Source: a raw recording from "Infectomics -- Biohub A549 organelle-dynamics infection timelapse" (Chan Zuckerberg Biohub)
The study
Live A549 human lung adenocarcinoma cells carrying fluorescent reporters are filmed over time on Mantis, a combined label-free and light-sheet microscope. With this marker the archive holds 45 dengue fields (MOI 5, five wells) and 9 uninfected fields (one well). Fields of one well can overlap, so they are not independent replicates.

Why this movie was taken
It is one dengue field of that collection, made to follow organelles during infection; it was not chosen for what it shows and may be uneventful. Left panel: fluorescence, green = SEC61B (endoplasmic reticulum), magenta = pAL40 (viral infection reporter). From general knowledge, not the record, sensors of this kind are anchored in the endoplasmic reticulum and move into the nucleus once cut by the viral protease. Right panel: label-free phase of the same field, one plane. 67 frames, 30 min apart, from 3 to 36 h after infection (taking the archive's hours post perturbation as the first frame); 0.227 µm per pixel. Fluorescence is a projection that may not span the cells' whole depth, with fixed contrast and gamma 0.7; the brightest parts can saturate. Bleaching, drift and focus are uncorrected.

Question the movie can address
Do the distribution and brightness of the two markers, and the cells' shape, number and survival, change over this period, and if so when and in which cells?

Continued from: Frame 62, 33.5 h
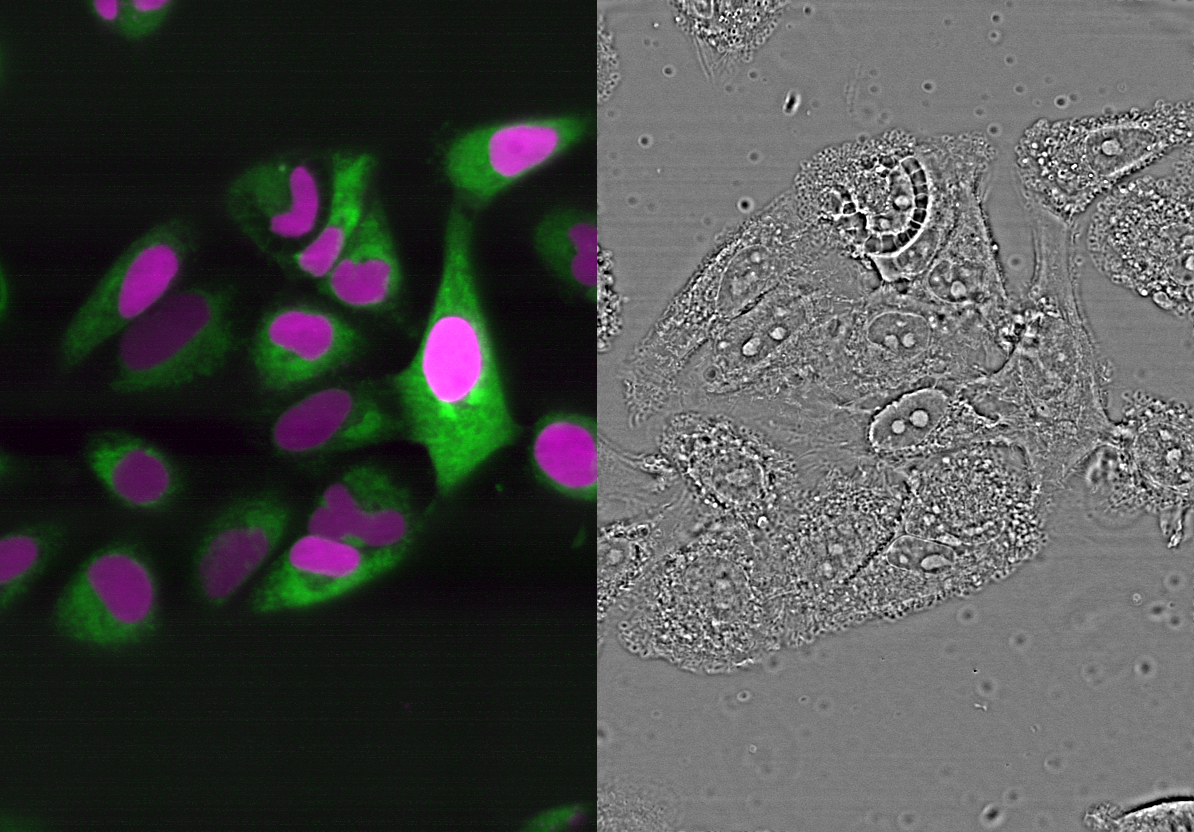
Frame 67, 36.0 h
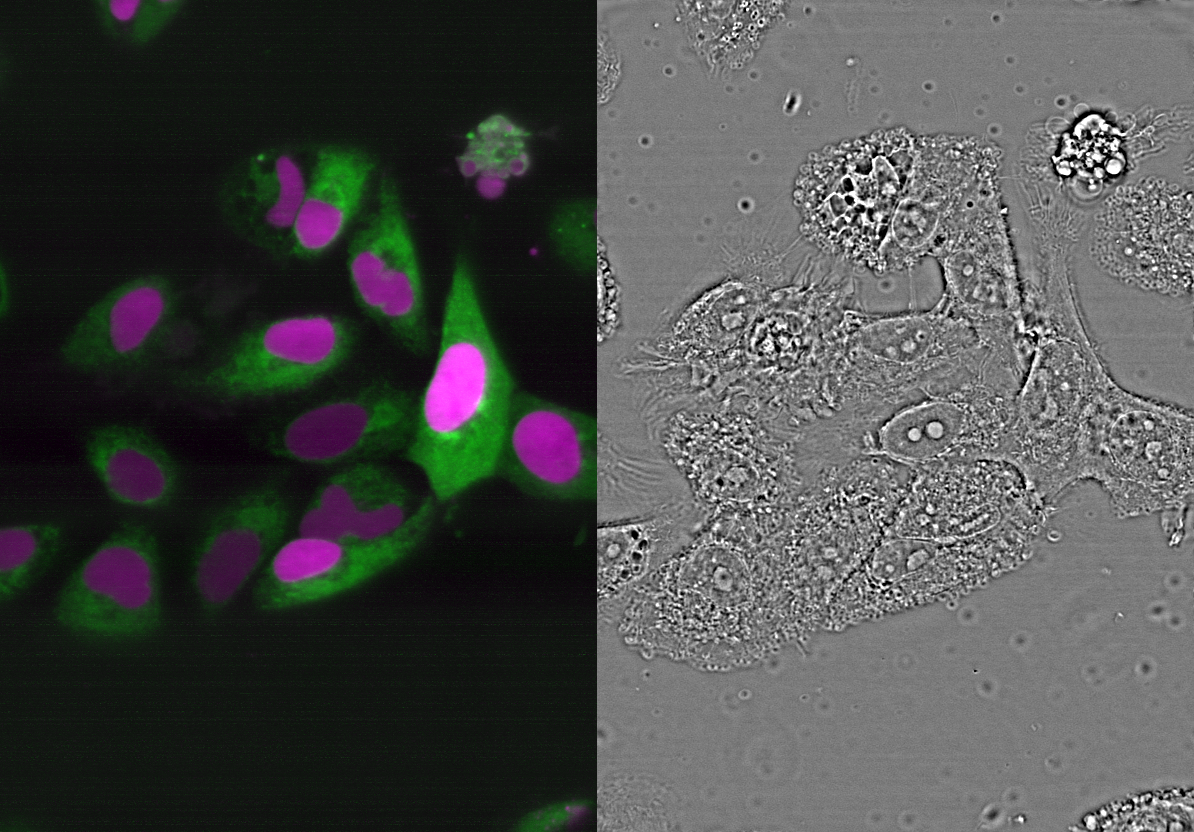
Death resumes in two reporter-positive cells, in two different ways. The upper-right cell, one of the bright pair born by 7.0 h, is spread at 33.5 h and rounds into blebs within half an hour, leaving retraction fibres. By 34.5 h pAL40 sits in separate rounded bodies, which persist while fluorescence fades, so apoptosis is likely.

The dim-nucleus cell on the left instead seems to lyse. By 35.0 h its nucleus shrinks and SEC61B breaks into a granular crescent; both markers then vanish by 36.0 h, leaving a flat, attached remnant with a collapsed nucleus in phase. Membrane rupture would release soluble pAL40, but losing SEC61B also suggests ER breakdown or loss of fluorophore. Necrosis-like death is probable, its trigger unknown.

Reporter level does not predict death here: this cell was weak, while the brightest, probably the blebbing cell's sister, survives. The top-left cell stays intact despite persistent vacuoles thinning its ER, and a cell at the left edge is newly vacuolated from about 34.5 h. The central cell stretches toward the lysed neighbour, so survivors remain motile. The uninfected fields keep dividing at this age and fill with cells, whereas no division is seen here; that fits an infection cost to the population, though it cannot assign dengue as the cause of any single death.

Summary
Dengue makes and cleaves its polyprotein at the ER. SEC61B marks that membrane, and pAL40, if it is a typical sensor, reports viral protease by moving from ER to nucleus. At 3 h the A549 cells are spread, with pAL40 on ER and in puncta. Nuclear pAL40 first rises convincingly at about 6-8.5 h and fills most reporter-carrying nuclei by 13 h, while cytoplasmic pAL40 falls. One cell stays dim and divides at 14 h; its daughters edge up by 16 h and then brighten together, probably as protease slowly builds up. Reporter-positive cells keep dividing until 22.5 h: pAL40 disperses when the envelope opens and refills daughter nuclei quickly. SEC61B often gathers beside indented nuclei, but spreading after division does this too. Large vacuoles appear from 22 h and disappear from several cells. Three neighbouring cells die, probably by apoptosis, at 26-27 h; two are daughters of the first cell to activate. From 34 h another blebs apart and one apparently lyses. Most visible cells survive to 36 h.

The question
Largely answered for the reporter. pAL40 clearly changes compartment, cell by cell, between the 3 h and 13 h frames, with the dim cell at 13 h as contrast. In the three uninfected fields checked, from one well, nuclei stay dark to 36 h, even after division, while infected fields in two other wells switch as here; the nuclear shift therefore goes with infection, and its timing fits a published dengue sensor (PMC9640912). SEC61B changes less: one-sided accumulation (20 h), clumps before two deaths and displacement by vacuoles, with no general ER collapse. Cell shape changes through division, migration and vacuolation (20, 25.5 and 36 h). Divisions raise cell number until 22.5 h; none is seen later and at least five cells die, although migration across the edges prevents an exact count. The area covered by labelled cells ends about a quarter lower than it began here, but roughly doubles in the two uninfected fields measured, where division continues. Honeycomb vacuoles were absent from the uninfected frames examined and present in both other infected wells. Vacuoles and lost growth are thus probably infection-linked; with a single control well and no viral staining, individual deaths cannot be assigned to dengue. Brightness is less certain because bleaching and focus are uncorrected.

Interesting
1. The dim cell's daughters switch on together after dividing, at similar rates. They may have inherited one slow infection; leakage of uncut sensor is less likely, as uninfected nuclei stay dark. Confidence is high for the synchrony, low to moderate for its cause. Track sister pairs with a protease inhibitor, a cleavage-resistant sensor and viral RNA staining.

2. Vacuolation is reversible in several cells. It could be recoverable ER swelling, macropinocytosis or endolysosomal stress. Confidence is high that it resolves, moderate that infection promotes it, low about its origin. Add dextran, a lysosomal marker and an ER-lumen marker, and score all infected and uninfected wells.

3. Death follows neither reporter level nor vacuolation: a dim cell lyses while the brightest survives. Yet the earliest cell to activate divides at 22.5 h and both its daughters die about four hours later, following ER clumping, so time since activation may matter more than level. Inherited mitotic damage or neighbour effects could also explain this pair. Confidence is high for the lineage, low for the mechanism, given so few deaths. Combine lineage tracking with chromosome, caspase and membrane-integrity reporters across all wells.

